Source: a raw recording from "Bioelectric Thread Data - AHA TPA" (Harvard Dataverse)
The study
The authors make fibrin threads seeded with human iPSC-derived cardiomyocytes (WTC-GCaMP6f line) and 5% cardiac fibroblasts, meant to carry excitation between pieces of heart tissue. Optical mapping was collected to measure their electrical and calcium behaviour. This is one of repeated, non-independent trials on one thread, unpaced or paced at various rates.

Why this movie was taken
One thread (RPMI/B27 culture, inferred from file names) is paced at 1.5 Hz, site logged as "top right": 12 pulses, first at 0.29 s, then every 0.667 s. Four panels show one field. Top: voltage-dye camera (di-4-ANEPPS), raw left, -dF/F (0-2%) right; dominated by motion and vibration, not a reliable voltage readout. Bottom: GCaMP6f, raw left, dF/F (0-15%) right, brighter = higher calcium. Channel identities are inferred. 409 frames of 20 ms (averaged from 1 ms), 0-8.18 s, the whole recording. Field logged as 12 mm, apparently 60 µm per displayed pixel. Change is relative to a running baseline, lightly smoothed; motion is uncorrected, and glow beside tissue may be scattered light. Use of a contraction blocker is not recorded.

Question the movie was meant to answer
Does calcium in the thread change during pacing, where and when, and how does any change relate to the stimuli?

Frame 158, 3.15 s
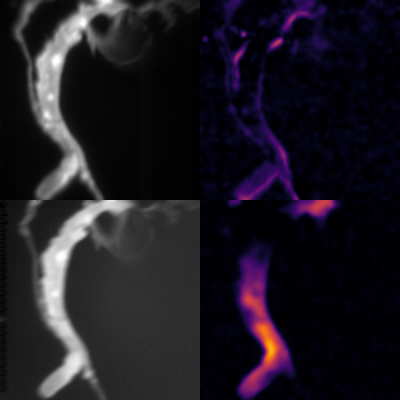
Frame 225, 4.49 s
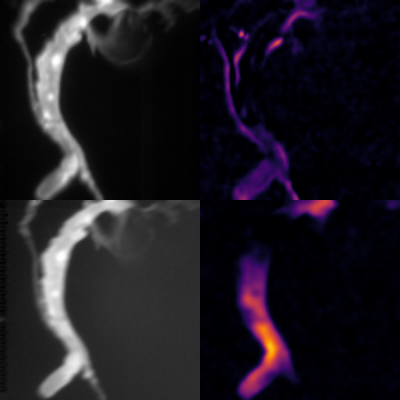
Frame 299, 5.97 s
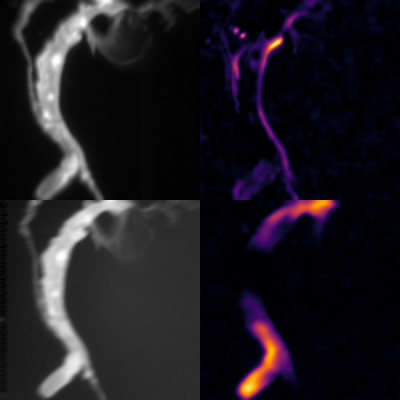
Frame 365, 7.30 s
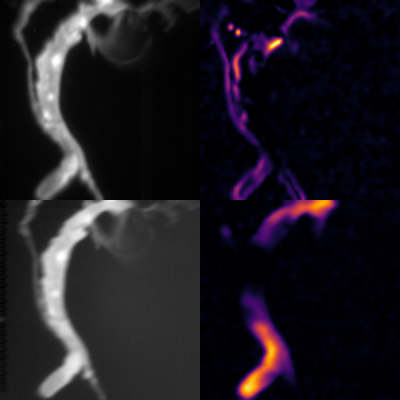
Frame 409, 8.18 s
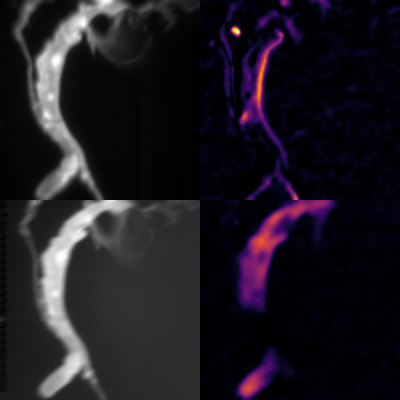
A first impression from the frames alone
An unpaced side strand fires on a slow clock, and its calcium may creep upward far more slowly than the main wave. GCaMP6f rises in the knot at about 2.6 s and again from about 7.2 s, with seven main-thread beats between. Each time, later activity appears farther up the strand: its upper end from about 2.95 s, and a site just above the knot from about 7.7 s. Rough distances (1-2 mm in 0.35 s, then about 0.5 mm in 0.5 s) suggest roughly 0.1-0.5 cm/s if each pair is one event, well below the main thread's 2 cm/s. Notes report a repeat interval of about 5 s in two other paced recordings. Inference: a few automatic cardiomyocytes linked by very weak or discontinuous coupling, perhaps through fibroblast gaps, protected from both the field pulse and the thread (like a parasystolic focus). Two events are few, and separate spontaneous clusters could mimic spread.

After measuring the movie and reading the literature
Slow side strand passes calcium upward with delays
Beside a paced heart-cell thread, one patch of a thin side strand lit up about every 5 seconds in all five paced recordings, and the next patch followed 0.2-0.5 s later after only 6 of 10 of these events.

Two results limit this finding. The one unpaced trial opened (003) shows no knot firing in 8.18 s, although the paced trials predict one or two events, so firing without pacing is not shown. And in the main movie the top of the strand fired at 2.95 s while the segment below it stayed silent, with no visible path around it, so a single chain from knot to top is not shown either.

What is seen is solid. The main thread answers the pacing, while the strand's knot brightens at 2.58 and 7.19 s by about 6%, against noise of 0.2%. The same spot fires twice in each of five paced movies, 4.6-5.3 s apart (10 events, mean 4.96 s). The segment just above follows after 6 of the 10 events, 0.19-0.49 s later, and never fires otherwise. The top fires five times, each 0.375-0.93 s after the knot. Unrelated timing would rarely give this order for the middle segment (below 0.001 for every window tried); for the top the case weakens to 0.013 with a 2 s window. Counts do not depend on the threshold.

The apparent creep is a series of steps: the knot lights almost at once, there is a wait at a fixed place, then the next segment lights across 0.7 mm in about 0.08 s. Raw and computed panels agree, the strand does not shift with events and empty background is flat. Averaging to 20 ms cannot create delays ten or more frames long. The movies are 8 s excerpts, so only one interval per trial is known, and a pattern such as every-second-firing cannot be judged.

The best reading is separate groups of cardiomyocytes, the knot passing activation to its neighbour across a weak junction that often fails. Whether the knot is a protected automatic focus or is driven by every seventh or eighth pulse remains open: intervals at 1.5 Hz lie near whole cycles, those at 1.7-1.75 Hz do not, and phases are too few. Coupling type, junction material and any role of fibroblasts are untested.

The nearest opened paper, PMC5929561, reports step delays of 102 ms and block across a fibroblast spheroid; simulations reach 71 ms (PMC5081362); parasystole in human stem-cell heart tissue has been modelled (PMC12900431). What is left is an unplanned imaged case in one thread, with longer delays and failure between firings. The record does not mention it and no source paper was found. Minute-long recordings with pacing switched on and off, plus staining of the step sites, would decide.

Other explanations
1. Pacing-driven high-ratio block (one knot event per 7-8 pulses). For: 1.5 Hz trials at 6.92, 7.85, 7.98 cycles; silent unpaced trial (0 of 1). Against: 8.41 and 8.25 at 1.7-1.75 Hz; phases over all 10 events scattered (R=0.24, p=0.58). About 35%; 15% left for mixed or modulated behaviour.

2. Separate spontaneous clusters mimicking spread. For: top without mid in 010 (1 of 5 top events); top order only p=0.013 with a 2 s window. Against: mid 6/6 after the knot, p<0.001 for all windows. About 5% for mid, 20% for top.

3. Off-field path or source for the top, which meets the image edge. For: no in-field path in 010; variable delay 0.375-0.93 s. Against: top followed mid in 4 of 4 other top events. About 25% for top.

4. Mechanical trigger by the knot's pull. For: could skip mid. Against: no event-locked shift above about 0.02 px, though smaller tugs are unresolved. About 10%.

5. Calcium wave without electrical step. Against: about 1 mm lit within 0.04 s, then a jump. Voltage unreadable. About 7%.

6. Motion, scatter, display or averaging. Against: raw and dF/F agree, same sites in 5 of 5 paced movies, dye camera flat. Below 2% for the knot and mid transients. The faint whole-strand rise in 003 at about 3.3 s is scatter: simultaneous and present in empty background.

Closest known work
Nearest: PMC5929561 (opened at passages), fused cardiac spheroids with a fibroblast spheroid between. Same: discontinuous conduction with a step delay, and block in 9/35 tissues. Differs: 102 ms mean delay, built by design, electrode-stimulated, voltage; here 190-485 ms, unplanned, calcium, failing from one firing to the next, no histology.

PMC5081362 (opened): model strands with myofibroblast inserts; delays 11-71 ms, failure from 1.44 mm, sometimes the far part activates first (one possible parallel to top without mid). It cites Gaudesius 2003, not opened.

PMC3123623 (opened at passages): fibroblast-linked single cardiomyocytes; 0.7-11 ms delays, intermittent loss of synchrony.

PMC10891142 (opened at passages): two-cell models with intermittent responses through fibroblasts.

PMC12900431 (opened at passages): hiPSC-cardiomyocyte phase resetting and modulated parasystole with delay into and out of the focus; concept the same, no imaged focus in a thread.

Left as new: an imaged instance in an engineered thread, with longer delays and firing-to-firing failure.

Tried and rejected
- Continuous slow creep: rejected; onsets are steps with faster spread inside segments.
- Strict chain knot-mid-top: broken by 010 at 2.58 s; no in-field bypass found.
- Regular 2:1 exit block: 4 of 5 movies fit, chance 16%, 016 passed both; dropped.
- Exit set by pacing phase: overlapping phases for passed (0.11-0.56) and failed (0.13-0.96) events; not supported, n small.
- Phase lock of knot to pulses (p=0.58) or local main-thread activation (p=0.165): inconclusive.
- Motion as cause: no event-locked shift.
- Dye-camera voltage step: none seen, but that panel is not reliable, so uninformative.
- Peak-finder hits for 'mid' and 'below' in 003: scatter from the main beat.

